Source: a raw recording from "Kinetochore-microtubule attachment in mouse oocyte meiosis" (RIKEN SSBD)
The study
The authors ask how the stability of kinetochore-microtubule attachments is regulated in space and time during meiosis I in mouse oocytes, and how this relates to the stretching of bivalents (paired homologous chromosomes).

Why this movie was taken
It is one of a set of recordings of oocytes carrying markers for two kinetochore layers, apparently to follow their positions over time; the exact purpose of this file is not stated. The oocyte expresses Hec1-mEGFP (green, outer kinetochore) and tdTomato-CENP-C (magenta, inner kinetochore). No treatment is stated; 'Nuf' in the file name is unexplained. Left: fluorescence, maximum projection of 17 planes 1.5 µm apart, so depth is lost and signals at different heights can overlap. Right: transmitted light, middle plane only. Each panel is 27 µm wide (0.060 µm per original pixel). There are 15 frames about 19.5 min apart, 0 to 272.7 min; 4 are missing and black. The folder says the first 5 h of meiosis I, but the stage at time 0 is not recorded. Whole-field jumps are probably microscope re-centring. Contrast is fixed per channel, images are smoothed (gamma 0.8), and bleaching is uncorrected, so weak signal may be background and dimming is ambiguous.

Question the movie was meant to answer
Where are the outer and inner kinetochore markers, and do their positions, spacing and relative arrangement change over this period?

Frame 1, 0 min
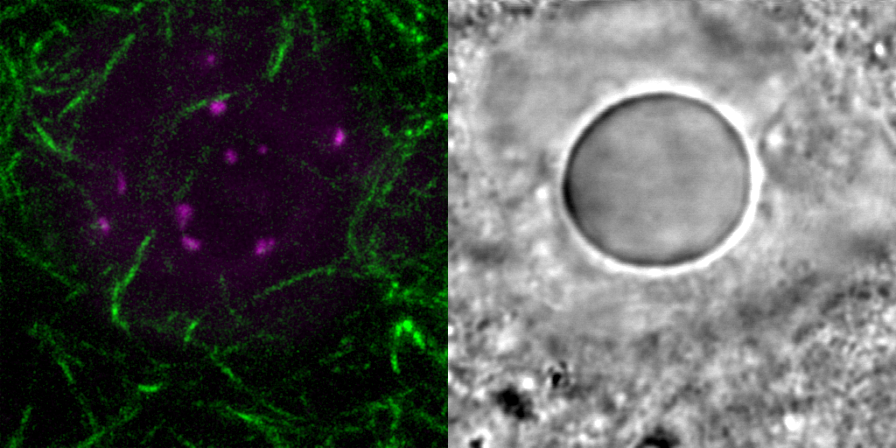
This mouse oocyte is still in prophase I, with its nucleus (the germinal vesicle) intact. Transmitted light shows a smooth, sharply bounded nucleolus about 11 µm across, and diffuse tdTomato-CENP-C fills the larger nucleus around it.

A mouse oocyte carries 20 bivalents, each with a pair of sister kinetochores on either homologue. CENP-C sits on centromeric chromatin and helps to recruit outer components, including the Ndc80 complex, whose Hec1 and Nuf2 subunits bind microtubules. After nuclear envelope breakdown, the spindle normally assembles around the chromosomes, and attachments stabilise as the bivalents stretch.

Here the two layers are largely apart. CENP-C marks only about ten foci, several around the nucleolus. That is far fewer than 40, so centromeres are probably clustered, though some foci may overlap in projection or be too weak to see. Hec1 instead decorates long, curved cytoplasmic filaments, probably microtubules bound by excess expressed protein. Those crossing the nucleus likely lie above or below it. A few CENP-C foci have a faint Hec1 overlap, too weak to establish outer-layer assembly.

The recording can therefore test whether Hec1 moves onto CENP-C sites once the envelope opens, and how the paired layers then separate and align.

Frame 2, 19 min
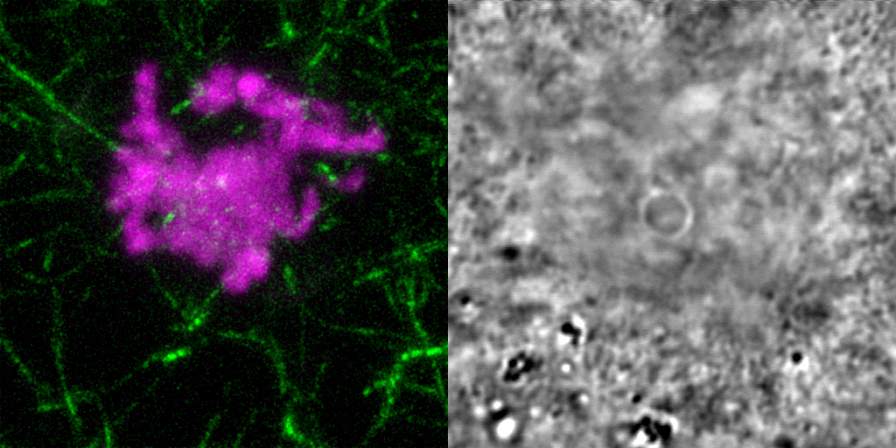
The oocyte is dismantling its germinal vesicle, and nuclear envelope breakdown has probably occurred. The nucleolus has shrunk from about 11 µm to a faint ring about 3 µm across in the middle plane, the diffuse nuclear CENP-C is gone, and granular cytoplasm reaches further toward the chromosomes. The envelope itself is not labelled, so its exact state remains uncertain.

The chromosomes have gathered into a mass about 17 µm wide with rod-like and curved arms projecting from it. CENP-C now coats whole chromosomes instead of marking only centromeric foci. Excess tdTomato-CENP-C from the nucleoplasm has probably bound chromatin as it condensed, perhaps helped by cell-cycle kinases. This coat therefore does not report inner kinetochores, which it largely hides.

Hec1 remains mainly on filaments, some now close to or between the chromosomes, though projection could create that overlap. A few faint specks lie over the mass, but no paired outer-kinetochore pattern is evident yet.

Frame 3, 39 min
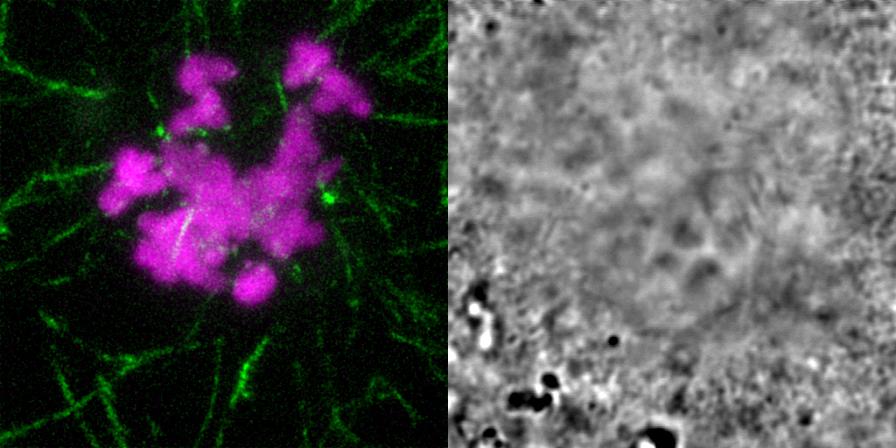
The chromosomes are condensing and separating into individual bivalents. The thin rods and curved arms at 19 min have given way to thicker, blunt bodies, several standing apart at the edge, while the rest still overlap in the projection. The whole set still spans about 16 µm, so the bivalents are becoming distinct without yet being drawn into a belt or plate. The nucleolar ring is gone from the middle plane, consistent with its continued disassembly, although it could have left that plane.

Hec1-decorated filaments now approach the chromosomes from several sides, and one about 3 µm long crosses the main mass. With the envelope probably open, microtubules can reach the bivalents, but projection cannot show contact or attachment. A few bright Hec1 spots beside chromosomes could be kinetochores, filament ends or small microtubule-organising centres. CENP-C still coats whole chromosomes, and Hec1 shows no regular pairs, so the spacing between kinetochore layers cannot be read yet.

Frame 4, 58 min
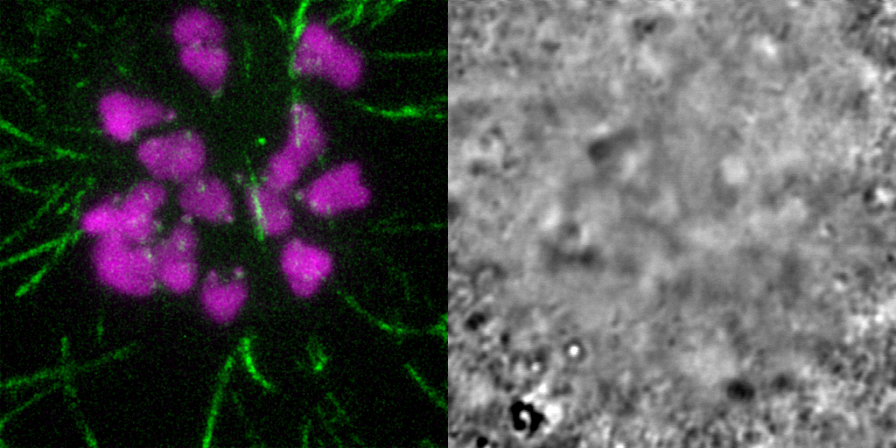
The bivalents have separated and now lie dispersed around a chromosome-poor centre, as expected in early prometaphase. The joined mass has resolved into about 14 compact bodies, most around 3 µm long. That is fewer than 20, probably because several overlap in projection. The set has widened from about 16 to 19 µm without forming a plate. Further condensation and microtubule pushing could both drive this, but neither force is visible directly.

Hec1 now marks small, faint specks on or beside many bivalents, probably early outer kinetochores. Several sit on tapered tips or paired bumps facing the centre, where CENP-C also extends. This suggests that centromeres are being drawn inward or keep an earlier clustered orientation. The chromosome-wide CENP-C coat and the close overlap still prevent a reading of inner-to-outer spacing.

A Hec1-decorated filament about 3–4 µm long lies alongside a central bivalent, and another passes along a neighbour. These could be lateral contacts, common early in oocyte spindle assembly, or just projection. No bipolar spindle is evident.

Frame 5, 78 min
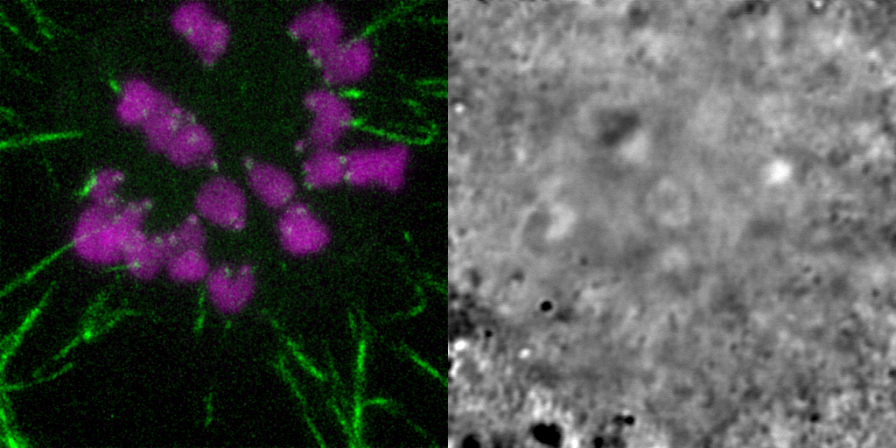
The bivalents remain dispersed in early prometaphase, and their outer kinetochores are becoming easier to pick out. Faint Hec1 specks now sit on small CENP-C-positive knobs at the tips or edges of many bivalents, including two neighbouring knobs on one bivalent at the edge of the set. Hec1 is therefore probably loading at centromeres, though the signal is still weak. Many knobs still face the interior, and the CENP-C coat still prevents reading of layer spacing.

The set is still about 19–20 µm across, with no belt or plate. Several bivalents have regrouped around a larger clear region, perhaps displaced by growing microtubules, though drift or rotation could also contribute.

The Hec1-decorated filaments that lay along bivalents at 58 min are gone, so those contacts, if real, were short-lived. Filaments now mostly surround the set, a few ending at its outer bivalents. The clear interior need not lack microtubules: Hec1 may mark only certain bundles, leaving an early spindle unseen.

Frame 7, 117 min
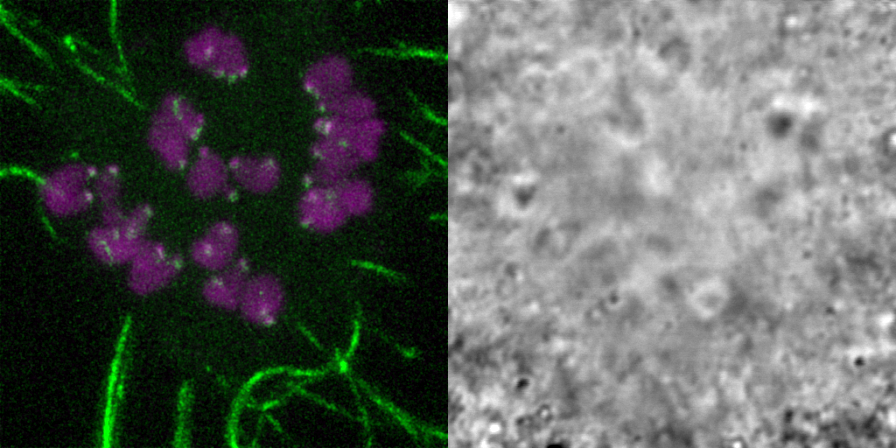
The outer kinetochores are maturing, while the bivalents remain in a dispersed, prometaphase-like state. Hec1 at chromosome knobs and edges is about 1.5 times brighter than at 78 min, which bleaching cannot explain, so centromeres have probably recruited more Hec1. Filaments are no sparser than before, so this gain is not yet at their visible expense. Local CENP-C foci also stand out better as the chromosome-wide coat dims, through bleaching, CENP-C loss from the arms, or both.

On some knobs Hec1 lies beside CENP-C, but most of these displacements, about 0.1–0.2 µm, point the same way whichever direction the knob faces. That pattern fits an offset between the two channels, so it does not show separate layers. Several Hec1 signals are short streaks about 1 µm long, perhaps elongated or adjoining sister kinetochores, or short microtubule segments.

Many kinetochores still face the interior, but at least one points outward, so the bivalents share no common axis. The set remains about 20 µm across, with no belt, plate or clear stretching. Hec1-decorated filaments stay mainly peripheral, now including long, curved bundles and a bright junction that could be a microtubule-organising centre. Sustained bipolar pulling is therefore not evident.

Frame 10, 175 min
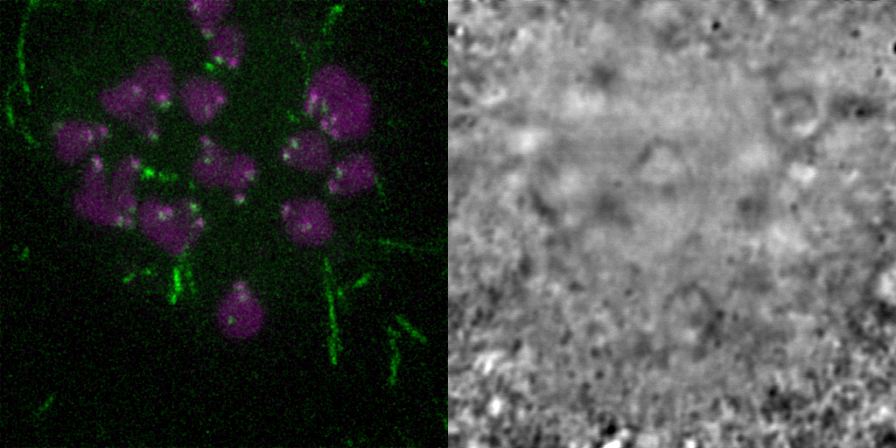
The bivalents remain in a dispersed, prometaphase-like state, while their kinetochores become more discrete. Most are compact bodies about 3 µm across, scattered over at least 20 µm with one extending past the field, so there is no belt, plate or clear stretching. The long gap prevents following individual bivalents.

Local CENP-C foci now stand out from the chromosome coat, which has lost about a third of its signal since 117 min while the foci have not dimmed. Uniform bleaching would weaken both, so CENP-C is probably leaving the arms. An isolated bivalent carries two close foci on an inward knob and a Hec1 spot about 1.8 µm away, possibly its other homologue's kinetochore. Elsewhere Hec1 sits mostly about 0.1–0.2 µm from CENP-C, usually on the same side regardless of how the kinetochore faces, so channel offset rather than layer spacing probably sets this displacement.

The thick peripheral Hec1 filaments have given way to fewer, thinner or shorter ones, covering about 3% of the surrounding cytoplasm instead of 11%. One short bundle ends at a bivalent and a bright patch lies in the chromosome-poor interior. Kinetochores show no matching gain in Hec1, so microtubule bundles have probably been remodelled or lost Hec1, though re-centring and bleaching may contribute. Sustained bipolar pulling is still not evident.

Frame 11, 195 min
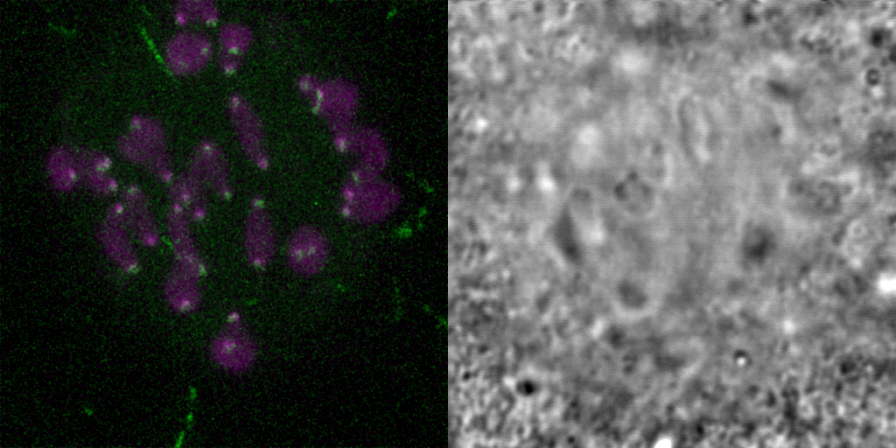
Some bivalents are now being stretched, the first sign in this movie of sustained opposing pull on homologous kinetochores. At 175 min nearly all were compact; now several interior ones are narrow and elongated, with CENP-C foci and Hec1 at both ends. The clearest spans about 4.2 µm between its end signals and five others about 3.1–3.8 µm; its long outline also appears in transmitted light. Rotation into the image plane could add apparent length, but narrowing favours real stretching.

These long axes are roughly parallel, so a bipolar spindle has probably formed along that direction, though its microtubules are not resolved. Outer bivalents stay compact, many with kinetochores facing inward, so they have probably not bi-oriented. In other mouse oocytes, too, chromosomes in the inner spindle stretch earlier than those further out (PMC12457643). The set still spans over 20 µm without a plate, so stretching has begun before alignment.

Hec1 now mostly marks kinetochores, with few peripheral filaments left. It appears outside CENP-C at some tips, but the offset between channels can do this, and the homologous ends lie equally far apart in both markers. Separate layers are therefore not resolved.

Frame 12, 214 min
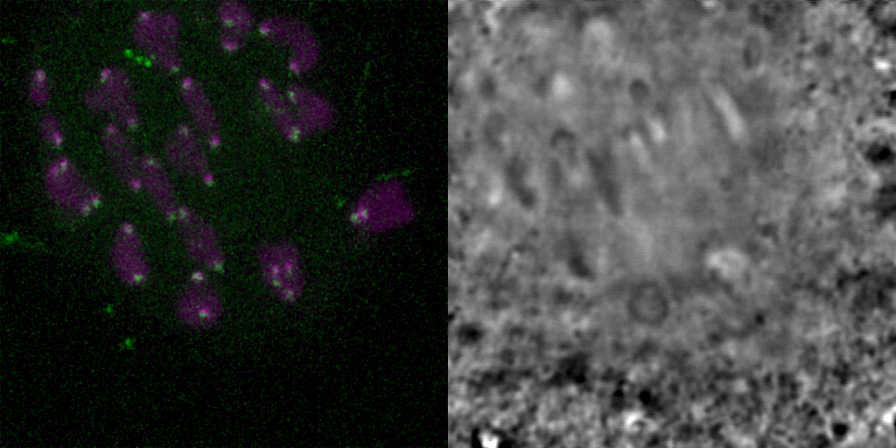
More bivalents have bi-oriented, so opposing pull is spreading through the set rather than stretching the same few further. About ten are now elongated, including some nearer the edge, with CENP-C and Hec1 at opposite ends roughly 3–4 µm apart. The longest is no longer than at 195 min.

Their long axes now share one slanted direction, which strengthens the case for a bipolar spindle. In transmitted light, a granule-poor region holds a rod-shaped bivalent and faint parallel streaks, probably spindle fibres.

Alignment still lags: bivalent centres are spread over about 12 µm along this axis, without a plate. One compact outlier has its kinetochores facing the set, so it is probably not yet bi-oriented. At the opposite edge, two short chromatin bodies lie end to end on the shared axis, with outer foci 4.0 µm apart and almost no CENP-C coat between them. They could be one bivalent drawn thin, two homologues that have come apart, or two neighbours, so homologue separation is not established.

Hec1 lies on average about 0.05 µm outside CENP-C per end when both ends of a bivalent are compared, which cancels the channel offset. That fits its outer position, but individual bivalents scatter too widely to show a change in spacing.

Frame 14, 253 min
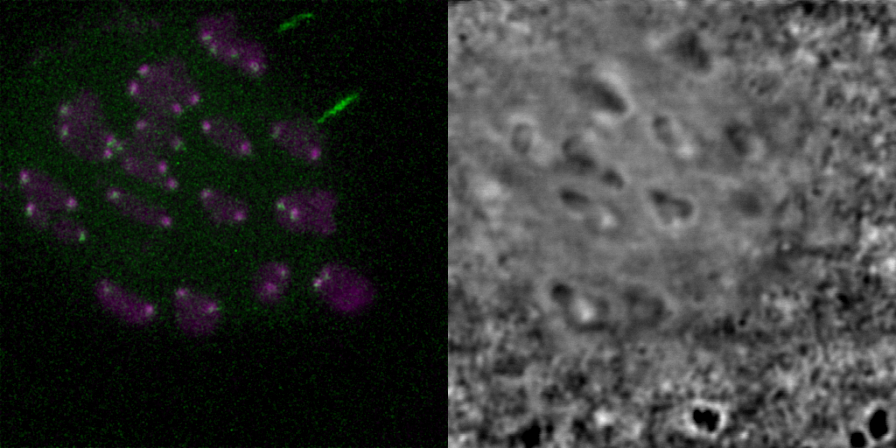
The bipolar spindle has probably turned while keeping its bivalents under opposing pull. Most elongated bivalents still share one axis, with CENP-C and Hec1 at opposite ends, but that axis lies roughly 35–40° from its direction at 214 min. Whole-oocyte rotation would look the same. End signals are now about 2.5–3.7 µm apart, so stretching has not increased; slight shortening could mean lower tension or tilt out of the plane.

Alignment has not advanced. Bivalent centres spread over about 15 µm along the new axis, or more including the farthest outlier, with no plate. Two compact bivalents at one side keep their Hec1 and CENP-C toward the rest of the set and are probably not yet bi-oriented.

In transmitted light, several bivalents sit inside a broad granule-poor zone, and weak diffuse Hec1 fills a similar area, probably spindle-associated or soluble protein. Two short Hec1 bundles remain outside it. Hec1 and CENP-C still adjoin or overlap at bivalent ends, without a measurable spacing change.

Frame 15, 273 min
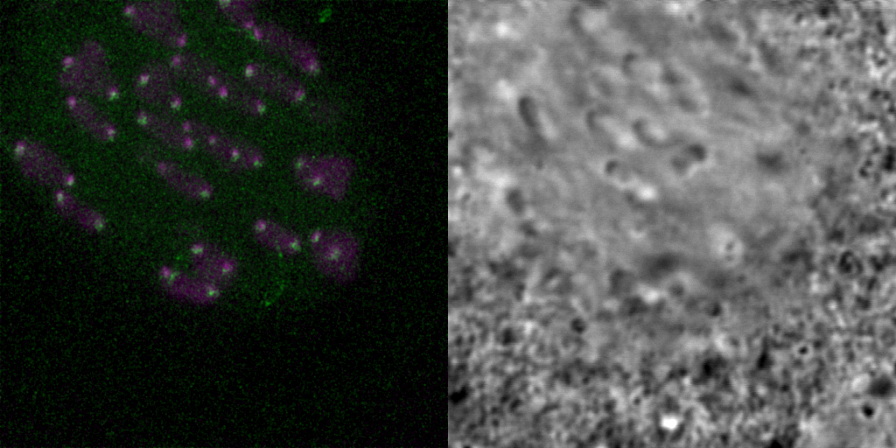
The spindle has probably held its orientation while keeping most bivalents under opposing pull. Their shared axis stays within about 10° of its direction at 253 min, and faint parallel streaks in the granule-poor zone fit spindle fibres. End signals are now typically about 3.2 µm apart and at most about 3.7 µm, so the slight shortening at 253 min has not continued. It was more likely tilt or fluctuating tension than lasting relaxation.

Congression remains incomplete. Many bivalents are stretched well away from any common plane, their centres spread over about 14–15 µm along the axis, and two compact ones at the same side still hold both layers toward the set, probably not yet bi-oriented. Two bodies at the edge of the set overlap too much to judge.

Hec1 and CENP-C remain paired at bivalent ends. Kinetochore Hec1 is about as bright as at 195 min, arguing against outer-layer loss, but no brighter, although the filaments have now almost vanished. The movie therefore shows kinetochores loading Hec1 first and filaments losing it later, not a visible transfer between them. Homologous kinetochores have separated, without a resolved change in inner-to-outer spacing.

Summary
This mouse oocyte goes from an intact germinal vesicle to a spindle that probably pulls homologous kinetochores in opposite directions. At 0 min, CENP-C marks about ten centromeric foci in the nucleus, while Hec1 decorates cytoplasmic filaments, probably microtubules. By 19 min the nucleus is being dismantled and CENP-C coats whole chromosomes. The bivalents condense into separate, compact bodies around a chromosome-poor centre by 58 min. Hec1 then builds up at their centromeric knobs, faintly at 58–78 min and clearly by 117 min, many facing inward. Its cytoplasmic filaments thin out only later, between 117 and 195 min. Through 175 min the bivalents stay dispersed and mostly unstretched.

By 195 min some bivalents have elongated, with both markers at opposite ends. About ten share one axis by 214 min, strong though indirect evidence of a bipolar spindle, whose microtubules are mostly unresolved. That axis turns by about 35° by 253 min and holds to 273 min. Bivalents never align into a plate, and no homologue separation is established, so the oocyte probably ends in prometaphase I.

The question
The movie answers this partly. The change in position is clear: Hec1 is mainly on filaments at 0 min, joins CENP-C at centromeric knobs from 58 to 117 min, and lies with it at opposite bivalent ends from 195 to 273 min. Paired end signals lie about 2.3–4.2 µm apart over that period, typically 3.5 µm at 195–214 min and about 3 µm afterwards, so stretch does not keep growing. That distance separates homologous kinetochores, not the two layers of one kinetochore.

Where Hec1 seems to cap CENP-C, most of the displacement, about 0.15 µm, points the same way throughout, even after the spindle axis turns. It is therefore an offset between the channels. Comparing both ends of each bivalent cancels it and leaves Hec1 about 0.02–0.05 µm outside CENP-C at 214–273 min, with none detectable in six bivalents at 195 min. That fits the expected order of layers, but scatter, projection and the CENP-C coat prevent any claim that spacing changes. Missing frames and the long interval also leave the onset of stretching between 175 and 195 min unresolved.

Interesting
1. Kinetochores gain Hec1 before the filaments lose it. Kinetochore signal rises to 117 min while filaments still cover about a tenth of the cytoplasm; filaments then fall to about 3% by 175 min and 1% by 195 min, with no further gain at kinetochores. A simple exchange between them is therefore unlikely; cytoplasmic bundles may instead be dismantled or lose Hec1 as the spindle forms. The order is clear, the cause uncertain, and bleaching or re-centring could contribute. Photoconvertible Hec1 with a microtubule marker could trace it.

2. CENP-C coats chromosome arms after nuclear breakdown, then fades to leave centromeric foci. From 117 to 273 min the coat loses more than half its signal while the foci do not dim, so uniform bleaching alone is a poor explanation. Excess protein may bind condensing chromatin and later leave. The coat could still be an expression artefact, and foci could be refilled from the arms. Endogenously tagged CENP-C or antibody staining, with bleaching controls, would tell.

3. Most bivalents are stretched by 273 min without a plate, while two compact ones at the same side keep both markers facing the set. Tension may develop before alignment, leaving peripheral bivalents pulled from one side; inner chromosomes also stretch first in other mouse oocytes (PMC12457643). The lag is clear within this movie; the attachment type is a guess. Longer 3D tracking with labelled spindle poles, plus cold-stable microtubule staining, could test it.

